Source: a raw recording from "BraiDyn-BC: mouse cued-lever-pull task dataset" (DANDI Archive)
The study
An open dataset of 25 mice filmed over 15 sessions while learning to pull a lever with the right forelimb within 1 s of a tone and hold it for water; it also has rest and sensory-stimulation recordings.

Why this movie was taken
It is one of many recordings made to link cortex-wide activity to behaviour; nobody chose this clip for what it shows. Awake, head-fixed male VG1-GC#60 (VGluT1-Cre::Ai162, 109 days old), training day 1. GCaMP6s in excitatory neurons, wide-field through the intact skull: population calcium, not single cells. Olfactory bulbs at top, visual cortex at bottom, left hemisphere on the left. Left panel: blue-excited fluorescence. Right panel: blue minus violet dF/F against each pixel's 25th percentile, -2.9% (black) to +23.6% (white); some blood-flow signal remains on vessels. 199 frames, 0-59.4 s, about 0.3 s apart, each averaging 9 raw frames, so fast changes are blurred. Scale not recorded. Tones (0.2 s) at 3.9, 10.9, 19.6, 26.8 s; water at 4.7, 11.8, 20.0, 27.3 s. Main pulls 4.7-6.6, 11.7-14.9, 19.9-22.3, 27.7-30.2 s; brief pulls 27.3 s and repeatedly 34.1-58.1 s. Licks 4.2-4.4, 11.2-14.4, 19.8-21.2, 27.0-28.4 s.

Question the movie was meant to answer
Does activity across the dorsal cortex change around tones, pulls, licking and water, and if so where and when?

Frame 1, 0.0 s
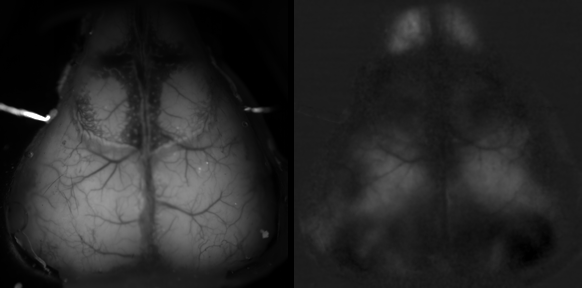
The excitatory neurons across this mouse's dorsal cortex and olfactory bulbs carry GCaMP6s, which brightens when spiking lets calcium in, so each point reports a local population, including axons and dendrites as well as cell bodies. Frontal motor areas help drive the forelimb and tongue, somatosensory areas behind them receive touch and body-position input through the thalamus, and visual areas lie at the back. Callosal axons and shared thalamic and neuromodulatory input tend to couple the hemispheres. The recording asks how these areas change around tone, lever pull, licking and water in an animal on its first training day, when the tone probably means little yet.

No tone, logged pull or lick has occurred, but the cortex is not silent. Both olfactory bulbs are raised, perhaps through sniffing or odour input, and a roughly mirror-symmetric band is moderately active behind the coronal suture, probably limb and trunk somatosensory cortex reaching toward parietal cortex. Frontal and most visual cortex sit near their low baseline, lowest in the right posterolateral cortex. This patchy, bilateral pattern fits ongoing activity in an awake mouse, possibly with small unlogged body movements. The dark branches crossing it are surface vessels that absorb light, not silent neurons.

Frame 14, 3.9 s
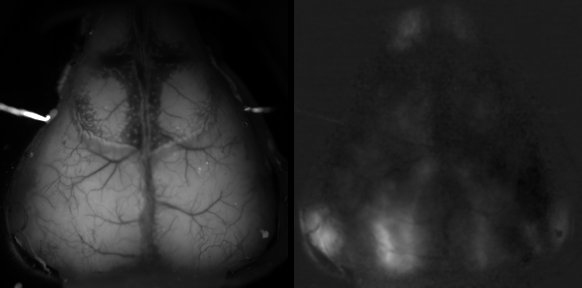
Activity has shifted from the body-sensory cortex to the back of the brain, and this happened before the tone could have caused it. The somatosensory-parietal band fades within about 0.6-1.2 s, close to the speed at which GCaMP6s dims when firing drops, so the opening pattern was probably the tail of a brief bout, perhaps a body movement.

The left posterolateral cortex then brightens by 1.8 s, possibly auditory or temporal cortex or a lateral visual area. Left medial visual cortex follows by 2.7 s and strengthens through 3.9 s, with only a weak partner on the right. Small paired spots beside the midline, probably anterior retrosplenial or adjacent cortex, rise with it.

This left bias could reflect right-eye input or a gaze shift, but spontaneous visual activity would look similar. Both bulbs dim and partly recover, perhaps with changing sniffing. Frontal motor cortex stays low, showing no clear build-up before the first logged licks and pull.

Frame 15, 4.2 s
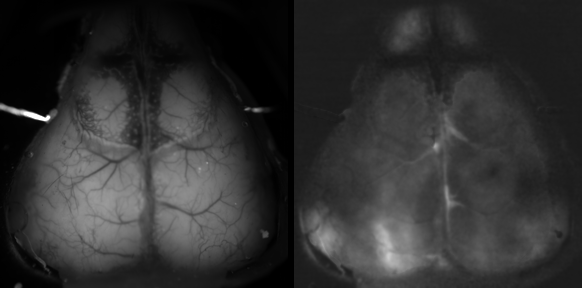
Much of the dorsal cortex becomes more active together just after the first tone and as licking begins, half a second before the logged pull. Both frontal areas rise modestly above their earlier low level, the right posterolateral cortex joins the left, and both bulbs brighten. So broad and bilateral a rise probably reflects arousal and movement preparation, through shared thalamic and neuromodulatory drive, more than a purely auditory response; in a visual wheel-turning task, widespread bilateral activity likewise preceded movement (PMC8324299). Startle, sniffing or the licking itself could also contribute, and 0.3 s frames cannot separate them. The left visual focus, already active before the tone, persists.

The bright midline line and its branches are the sagittal sinus and veins draining into it, not neurons. The sinus's dark blood column narrows from one side without moving, within one frame, which is too abrupt for ordinary activity-driven blood flow. Effort or body movement, which the load sensor puts at about twice the session average over 4-6 s, probably changed venous filling, so less light was absorbed, unequally at the two wavelengths. Part of the diffuse rise could therefore be vascular too.

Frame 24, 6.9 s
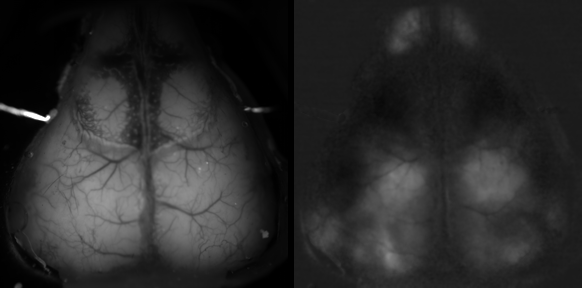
The widespread activation narrows to body-sensory cortex while the mouse holds the lever. Both frontal areas peak near 4.8 s, as the pull and water begin, then fade from 5.1 s and are back near baseline by 6.0 s, although the pull lasts until 6.6 s. Frontal populations are thus most active around movement onset, perhaps through motor commands plus arousal. The venous flare had already peaked at 4.2 s, so the further frontal rise was probably partly neural, although some venous signal outlasts it.

Somatosensory-parietal cortex, probably limb and trunk areas, rises on both sides together and peaks at 5.1 s on the left, opposite the pulling limb, at about 10% against 7% on the right. The left then eases while the right holds, so by 6.9 s they are more alike, at about 8% and 6.5%. Touch and proprioceptive feedback, bilateral posture and callosal coupling could explain this, with slow GCaMP decay prolonging it.

The frontal and lateral dimming could reflect reduced firing or residual blood-flow signal. Left visual cortex stays strongly active until about 5.4 s and then wanes, while the bulbs stay raised. With no licks logged after 4.4 s, this sequence is unlikely to reflect water consumption.

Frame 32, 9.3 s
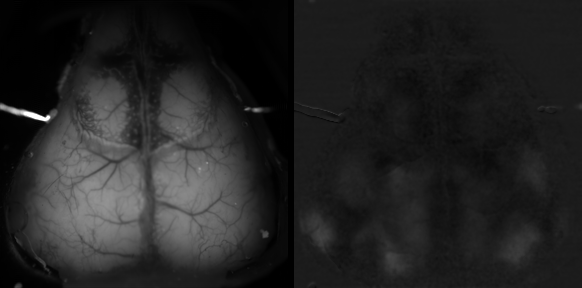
The body-sensory cortex falls quiet after the lever is released at 6.6 s. Both somatosensory-parietal patches stay bright at 7.2 s, lose most of their signal by 7.8 s and are nearly gone by 8.4 s. The delay and speed fit the end of limb and posture feedback followed by GCaMP6s decay. The bulbs also dim by 7.8 s, perhaps because sniffing or arousal subsides.

Frontal cortex returns from its dip to near baseline by about 8.4 s, without a new burst at release. The darkest patch that remains lies in left anterior somatosensory cortex, probably the forelimb area that was strongly active during the pull, and falls about 2% below baseline at 7.8 s; lateral cortex on the right is darkened too. Slow recovery after strong activity fits residual blood-volume signal, though reduced firing is also possible.

Posterior cortex stays active without a logged action: the left posterolateral area strengthens at 7.8-8.1 s, then weakens as the right posterior area becomes clearer, and left medial visual cortex persists at a declining level. This probably reflects ongoing visual or internally generated activity. Faint bilateral lateral patches near 9.0 s could be whisker cortex, perhaps from unlogged whisking.

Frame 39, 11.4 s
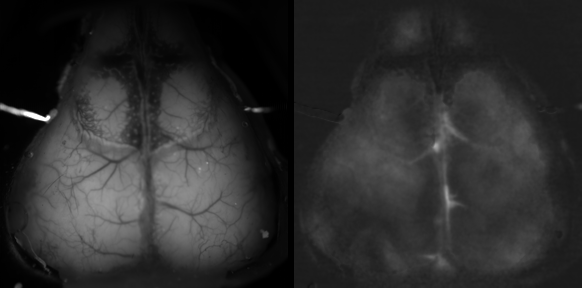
The second tone, at 10.9 s, is followed by the same cortex-wide activation as the first. The cortex is still quiet at 10.8 s, rises broadly by 11.1 s and strengthens by 11.4 s, before the logged pull at 11.7 s. This timing argues for arousal, sound-evoked startle or movement preparation over water or lever feedback. Licking again starts about 0.3 s after the tone, so sound and orofacial movement remain inseparable.

Both frontal areas rise, most at their anterior and lateral edges, possibly including tongue-related motor cortex. Left body-sensory cortex and a right lateral strip also brighten, perhaps through unlogged forelimb, face or whisker movement. The sinus and veins flare again, so a repeatable change in venous filling, probably tied to movement, adds to the diffuse signal.

The bulbs had brightened by 9.9 s, so the tone did not start their activity; sniffing may have. The left posterior patches weaken steadily before the tone, but the right one brightens again from 10.2 s and is still active when the tone sounds, then merges into the general rise. Posterior activity thus keeps its own timing between trials.

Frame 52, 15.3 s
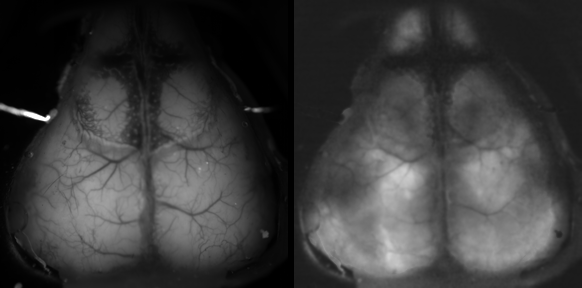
The second pull again recruits body-sensory cortex, and around its end this activity surges while a much larger response begins at the back of the brain. A left anterior somatosensory focus, probably forelimb cortex opposite the pulling limb, leads its right counterpart by about half a second near 11.4-12.0 s. The larger patches rise on both sides together, are strong by 12.6 s and hold, fitting sustained limb and posture feedback. They then climb to about 16% on the left and 12% on the right at 15.3 s, just after release at 14.9 s, so letting go or a body movement probably adds input. Small lateral hot spots, clearest on the right, may be face or forelimb areas.

Anterior and lateral frontal cortex stays raised through most of the pull, unlike in the first trial; licking until 14.4 s may sustain it here.

Visual and posterolateral cortex, mostly low during the hold, brightens on both sides between 14.7 and 15.3 s. The first release had no such flare, so release alone is insufficient. A body movement with arousal, or visual input, is more likely. The bulbs rise earlier, by 14.1 s, perhaps with sniffing. The sinus flares at 13.2 and 14.4 s and is already fading as posterior cortex brightens, so venous signal cannot explain the response, though broader blood-volume effects may contribute.

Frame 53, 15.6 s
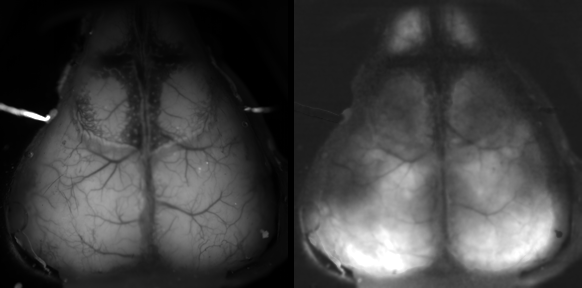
The excitatory populations at the back of both hemispheres are still being recruited, and strongly: within one 0.3 s frame, visual and posterolateral cortex climbs sharply, and part of left visual cortex reaches the top of the dF/F scale, so its true height is cut off. The bright streak there at 15.3 s is now absorbed into a broad active field, while on the right the rise is strongest laterally. So steep a rise with a slow indicator suggests many neurons began firing together.

This response is separate from limb feedback. Left body-sensory cortex, which peaked at 15.3 s, is already dimming after release at 14.9 s, the right changes little, and frontal cortex fades slightly, so a uniform arousal signal or whole-brain shift fits poorly. The bulbs brighten a little, perhaps with sniffing.

Shared visual input, such as an eye movement or a change in the scene, is plausible: in an anaesthetised recording of this same mouse, flashing light to one eye activates posterior cortex on both sides. A spontaneous bilateral event coupled through callosum and thalamus is also possible. No tone, lick or pull is logged here, and eye position is not shown, so these cannot be separated.

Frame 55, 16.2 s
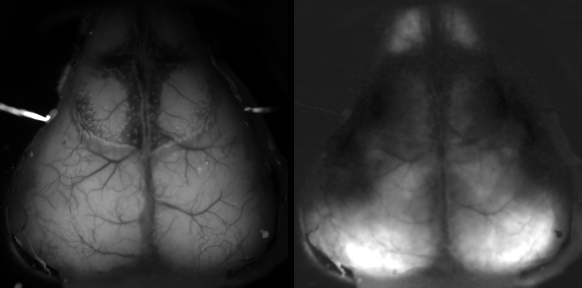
The posterior response reaches its peak while the rest of the cortex falls quiet. Right posterolateral cortex catches up with the left by 15.9 s, both nearing the top of the dF/F scale. By 16.2 s the active field is contracting: its anterior and medial margins dim, but a strong core persists on each side, in left visual cortex and right lateral visual or posterolateral cortex. Recruitment has probably slowed or stopped, with GCaMP6s decay holding up the cores, though some firing may continue.

Both body-sensory patches now fade, the right having lagged the left, as expected when limb and posture feedback ends after release. Frontal and lateral cortex darkens quickly on both sides, as after the first pull. Lower firing is likely, but delayed blood-volume increase after the movement could deepen the dip. The bulbs dim only slightly. This opposite behaviour of front and back further favours a visual or spontaneous posterior event over general arousal.

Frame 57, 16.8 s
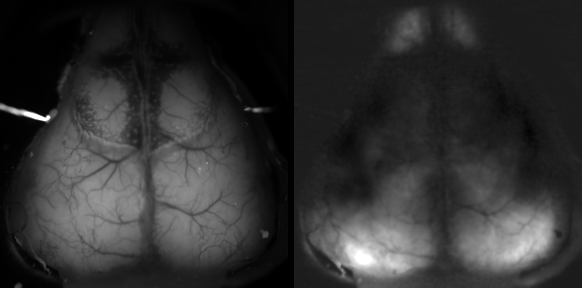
The posterior populations are now winding down, with little sign of fresh recruitment. Visual and posterolateral cortex dims on both sides through 16.5 and 16.8 s, gradually compared with its steep rise, as expected when synchronous firing drops and GCaMP6s signal decays over several hundred milliseconds. The decay is uneven: a compact focus in left visual cortex stays near the top of the dF/F scale while its surroundings fade, whereas the right side declines more evenly, leaving its lateral part strongest. The left focus may still be firing, or may simply have started from a higher peak; saturation of the display there could hide an early fall.

Both body-sensory patches keep fading together, nearly two seconds after release, so limb and posture feedback has probably ended. Medial frontal cortex also drops slightly, but the darkest anterior-lateral patches begin to lighten by 16.8 s, a slow rebound that fits receding blood-volume signal. The bulbs dim too, perhaps as sniffing or arousal subsides.

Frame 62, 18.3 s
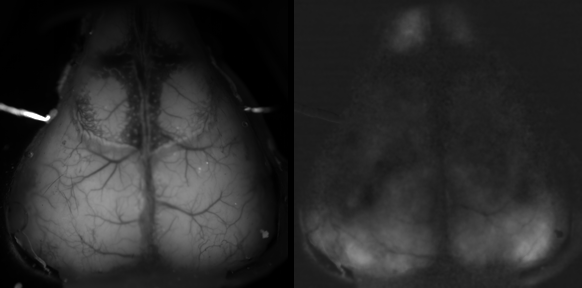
The bilateral posterior event has largely run its course, and the cortex is settling toward baseline with no logged tone, pull or lick. Visual and posterolateral cortex dims smoothly from 16.8 to 17.7 s, at a pace fitting GCaMP6s decay after firing drops. The bright left visual focus fades with its surroundings, so its earlier persistence probably reflected a higher peak more than prolonged firing.

The right side does not simply decay: its posterolateral cortex brightens again by 18.0-18.3 s into a compact patch while medial visual cortex keeps fading. A small, local population there has probably resumed firing, perhaps with new visual input or spontaneous activity, and without an equal partner on the left.

The residual somatosensory-parietal signal sinks away on both sides. The dark frontal and lateral patches mostly recover by 17.7 s, supporting receding blood volume, though recovering firing is possible; a left lateral parietal dip lingers. The bulbs dim, the right more than the left.

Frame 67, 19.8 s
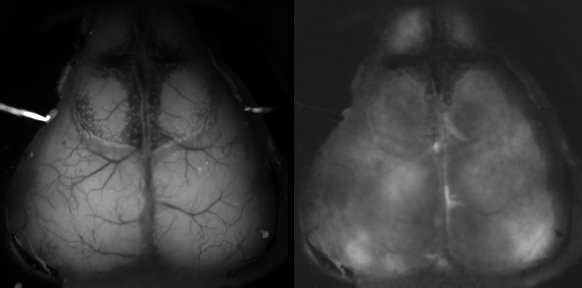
The third tone, at 19.6 s, again coincides with activation across the dorsal cortex, but the posterior populations first fire one more brief bout of their own. Left visual-posterolateral cortex joins the right at 18.6 s, so the right-sided renewal noted at 18.3 s was the start of a bilateral pulse, not a one-sided one. Both foci fade by 18.9 s and are faint by 19.2 s, fitting a short burst followed by GCaMP6s decay.

The general rise is already faint at 19.5 s and strong by 19.8 s. Averaging may place the tone inside the 19.5 s frame, so this is not good evidence of anticipation. Frontal cortex, the bulbs and left body-sensory cortex rise together around the first lick and pull, probably through arousal, movement preparation and perhaps early forelimb movement. The same posterior foci also re-brighten, this time standing out within the general rise. The sinus and veins flare for a third time, so movement or blood volume probably contributes again.

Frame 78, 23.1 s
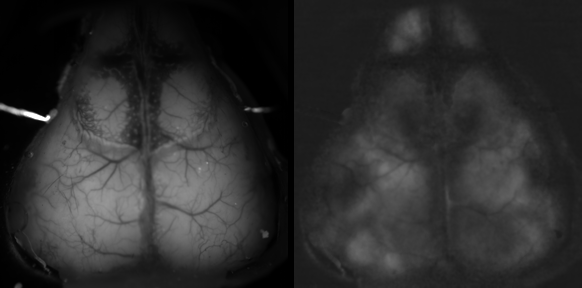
The third pull again holds body-sensory cortex active, while frontal activity tracks licking more closely than lever holding. Both somatosensory-parietal patches rise together and are strong by 20.1-20.4 s, the left at about 13%, opposite the pulling limb, the right at about 9%. This left bias fits right-limb feedback, with posture signals or callosal input on the right. Both sag slightly and climb again at 21.6-22.2 s, with the veins, just before release at 22.3 s, as in the previous pull, perhaps as the limb or body shifts. By 23.1 s both have lost about half their signal.

Anterior and lateral frontal cortex is high at 20.4-21.0 s and weaker by 21.6 s, just after licking ends at 21.2 s but with the lever still held. Across three trials this favours a tongue-motor or licking-related contribution, though arousal and blood volume could also shape the decline.

The posterior foci peak near 20.4 s, at about 17% on both sides, then fall by nearly half and stay at 9-10% through most of the hold. The second pull had no such early posterior response, so visual input or ongoing activity probably added to arousal. Release brings no new posterior flare, further weakening it as the cause at 15 s. The bulbs dip around 21.0 s, then recover, perhaps with changing sniffing.

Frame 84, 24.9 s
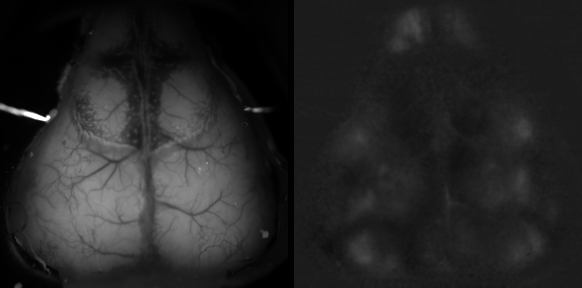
The cortex is returning to a quiet state after the third pull, with no logged tone, pull or lick, but body-sensory cortex keeps a tail. Both somatosensory-parietal patches first halve in about 1 s after release, as fast as after the first pull, then level off at roughly 4% from 23.4 to 24.3 s, two seconds after release, and only become faint by 24.9 s. Single-neuron GCaMP6s signals halve in about 0.5-0.65 s in other mice (PMC4177405), so decay alone would not readily hold this level. Limb or posture feedback probably continued at a low rate, perhaps through unlogged movement.

As that broad signal sinks, small paired lateral foci remain, perhaps face, whisker or forelimb cortex, the right anterior one clearest. Their bilateral pairing suggests localized activity from whisking or facial movement. Frontal cortex settles low without a new burst. The bulbs stay raised, the left peaking near 24.3 s, and then both dim, probably as sniffing changes.

The left posterior focus fades until about 24.3-24.6 s, then brightens slightly by 24.9 s, while right lateral visual cortex stays weakly active. This may be the start of another spontaneous or visual pulse, or only fluctuation, before the next tone.

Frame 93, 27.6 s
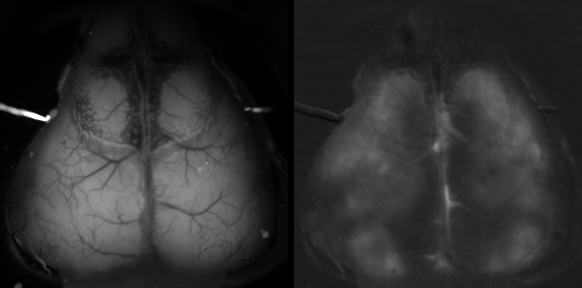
The fourth tone, at 26.8 s, is again followed by cortex-wide activation, but first the body-sensory cortex has a bout of its own. Both somatosensory-parietal areas brighten by 25.8 s without a logged pull or lick and mostly fade by 26.7 s, probably reflecting unlogged limb, trunk or whisker movement. The posterior foci change little, so the pulse suggested at 24.9 s did not develop clearly.

At 27.0 s, as licking begins, the sinus and veins flare while cortex has risen only faintly. By 27.6 s anterior-lateral frontal cortex and the left forelimb and lateral somatosensory areas are strong, at about 5-6%, while the larger body-sensory patches and posterior cortex rise less, to about 3-5%. The frontal rise spans licking, water and the brief 27.3 s pull, so licking, reward, movement and arousal remain mixed. The vessels' lead suggests that effort or movement alters venous filling before most of the cortical signal builds, and adds to that signal, though not to all of its regional pattern.

The bulbs dim this time, so their brightening is not a fixed part of the tone response; sniffing probably varies between trials.

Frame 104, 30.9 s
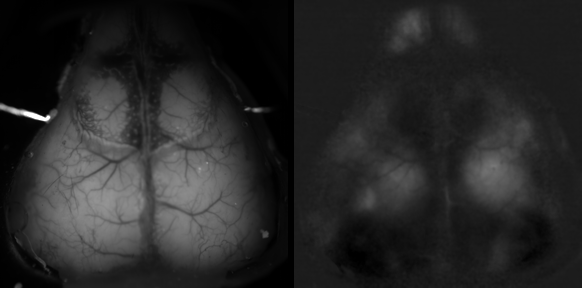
Lever holding again recruits body-sensory cortex, and here the response spreads in sequence. A compact focus in left anterior somatosensory cortex, probably forelimb, is bright by 28.2 s, opposite the pulling limb, and a matching right focus joins it by 28.5-28.8 s. Larger patches behind and medial to them, probably hindlimb and trunk cortex, emerge on both sides by 28.8 s and peak around 29.7-30.3 s as the forelimb foci fade. Limb feedback may thus give way to bilateral posture or bracing signals, and the paired foci suggest that the left paw or callosal input takes part too. After release at 30.2 s the left patch dims first, while the right stays strong.

Frontal cortex remains raised at 28.8 s and drops by 29.4 s, after licking ends at 28.4 s, again fitting a licking contribution.

Visual and posterolateral cortex fades from its tone-period activity and falls well below its surroundings by 30.3-30.9 s. Suppressed firing or delayed blood-volume increase could explain this, and dF/F cannot separate them. The bulbs brighten from 29.4 s, more on the left, perhaps as sniffing resumes. A small left focus at the patch's posterolateral edge lingers at 30.9 s.

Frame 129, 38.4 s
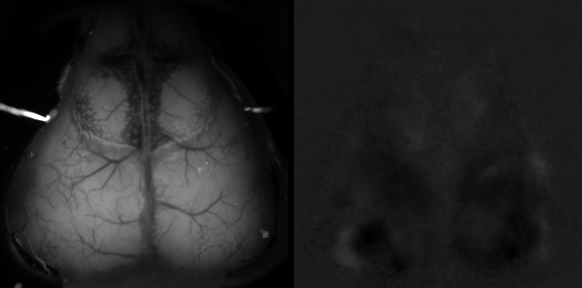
Brief pulls, logged repeatedly from 34.1 s, recruit the cortex without a tone or a lick, so neither is required for a broad response, although this one is several times smaller than in the rewarded trials. Body-sensory cortex has nearly faded by 32.1 s, the right side last, and is quiet at 33.3 s. It rises again at 34.2 s with the first pull, most in the left forelimb area, along with faint paired anterior frontal patches and the bulbs but only a slight venous change. After the 35.0 s pull both sides reach 4-5% by 35.4-35.7 s. This supports movement and arousal as common drivers. At 36.0 s the activity has narrowed to paired somatosensory-parietal patches, stronger on the right, probably bilateral posture feedback rather than right-limb input alone. They are gone by 37.2 s. The 36.5 and 37.4 s pulls bring only small rises of 2-3%, mainly in the left forelimb area.

Visual-posterolateral cortex recovers from its dip and fires before these pulls, strongest on the right at 33.3-33.6 s. Another bout peaks at 36.3 s, and a lateral rim stays active around a darker core to 37.2 s, perhaps higher visual areas outlasting primary visual cortex. Delayed blood volume could also darken the core, and the midline dip at 37.2 s. By 38.4 s the rim is faint, the bulbs are at baseline, and body-sensory cortex slips slightly below it.

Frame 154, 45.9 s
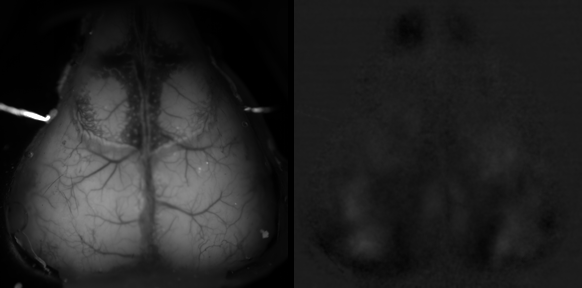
Posterior bouts now alternate with body-sensory activity, and brief pulls reverse the balance, without a tone or lick. Somatosensory-parietal cortex falls well below baseline on both sides from 38.7 s, past the bottom of the scale in places, as paired posterolateral foci brighten until 39.0 s. A broader visual and posterolateral bout peaks at 40.5 s, strongest at the left posterolateral edge but only about half as strong as near 16 s. The load sensor shows little body movement, so a visual or spontaneous drive is likely. The dip could reflect reduced firing or delayed blood volume. Vessels look pale across it, but they would if they simply carried less of the neural change, just as they look dark across active cortex.

Within a frame of the 40.9 s pull the dip is gone, the posterior bout halves, and medial frontal and midline cortex, probably retrosplenial, rises. The 42.2 and 42.6 s pulls bring a clearer response by 42.6-42.9 s: left forelimb area about 5%, somatosensory and medial frontal cortex about 3% on both sides. Limb feedback and movement commands would fit. Paired lateral patches, perhaps higher visual or whisker cortex, linger at 43.5 s, and a weaker rise at 44.7 s has no logged pull. The bulbs brighten to 43.2 s but drop below baseline by 44.4 s, possibly as sniffing subsides. Only faint posterior foci remain at 45.9 s.

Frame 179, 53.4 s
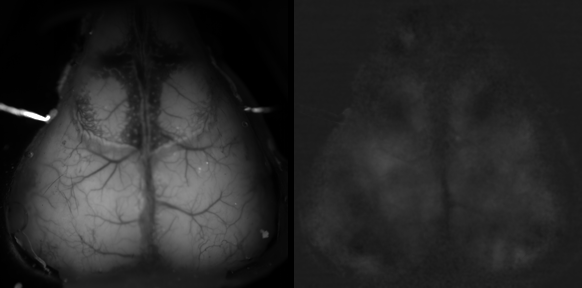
Posterior cortex and body-sensory cortex keep trading places, and each brief pull tips the balance toward the body. Visual and probably retrosplenial cortex rises by 46.8 s; after the 47.3 s pull it fades, and by 47.7 s the left forelimb area, both somatosensory areas and medial frontal cortex are up by 2-4%. Posterolateral cortex fires again at 48.0-48.3 s, and the 48.5 s pull is followed by a smaller body-sensory rise while the posterior drops about 2% below baseline at 49.2 s. Posterolateral rims around a darker core brighten at 49.8 s as body-sensory cortex dips, and the 50.1 s pull again lifts it by 50.4 s. The load sensor stays low, so small paw movements, perhaps with brief arousal, seem sufficient. The rim may be higher visual areas or a lateral part of primary visual cortex outlasting its centre, or blood volume may darken the core, most clearly on the right at 51.0 s.

At 52.2 s paired anterior-lateral frontal bands are strong, at about 4%, without a logged tone or lick, during a deep bilateral body-sensory dip. Licking may contribute to frontal activity elsewhere, but is not required. In resting mice this region also fluctuates spontaneously and less in step with posterior cortex (PMC10592480); unlogged jaw or whisker movement or pull preparation are alternatives. After the 53.1 s pull the bands and the dip are gone, and by 53.4 s weak widespread activity is strongest in the left forelimb area, fitting right-limb feedback.

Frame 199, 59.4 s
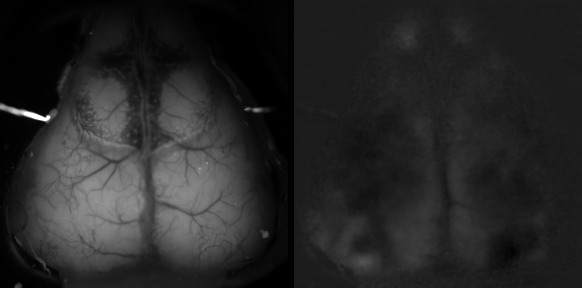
Posterior cortex fires again as body-sensory cortex drops, the same opposition seen before, and the last two brief pulls again interrupt it. Both somatosensory-parietal areas dip at 54.0 s with posterolateral rims around darker cores. After the 54.4 s pull the cortex rises broadly at 54.6-54.9 s, medial frontal cortex by about 3% and somatosensory cortex by about 2% above baseline, while the posterior falls and the bulbs brighten to 55.2 s. The dip then returns and stays at the bottom of the scale from about 56.1 to 57.6 s. Meanwhile posterolateral activity widens into medial visual and probably retrosplenial cortex, and anterior-lateral frontal bands climb to about 3.4% at 57.9 s, just before the last pull.

With the 58.1 s pull, body-sensory cortex goes from about -2% to +2% within one frame. So fast a recovery points to neurons resuming firing with the movement more than to slow blood-volume change, though the dip itself could still contain both. The bulbs fall below baseline at 57.0 s and rise slightly by 59.4 s, perhaps following sniffing. At 59.4 s only a left posterolateral rim and weak medial visual and midline activity remain, beside a dark right visual patch.

Across the minute, tones coincide with broad activation and holding with body-sensory activity, but similar, smaller patterns also follow brief pulls without tones, so this clip cannot isolate an auditory or learned response.

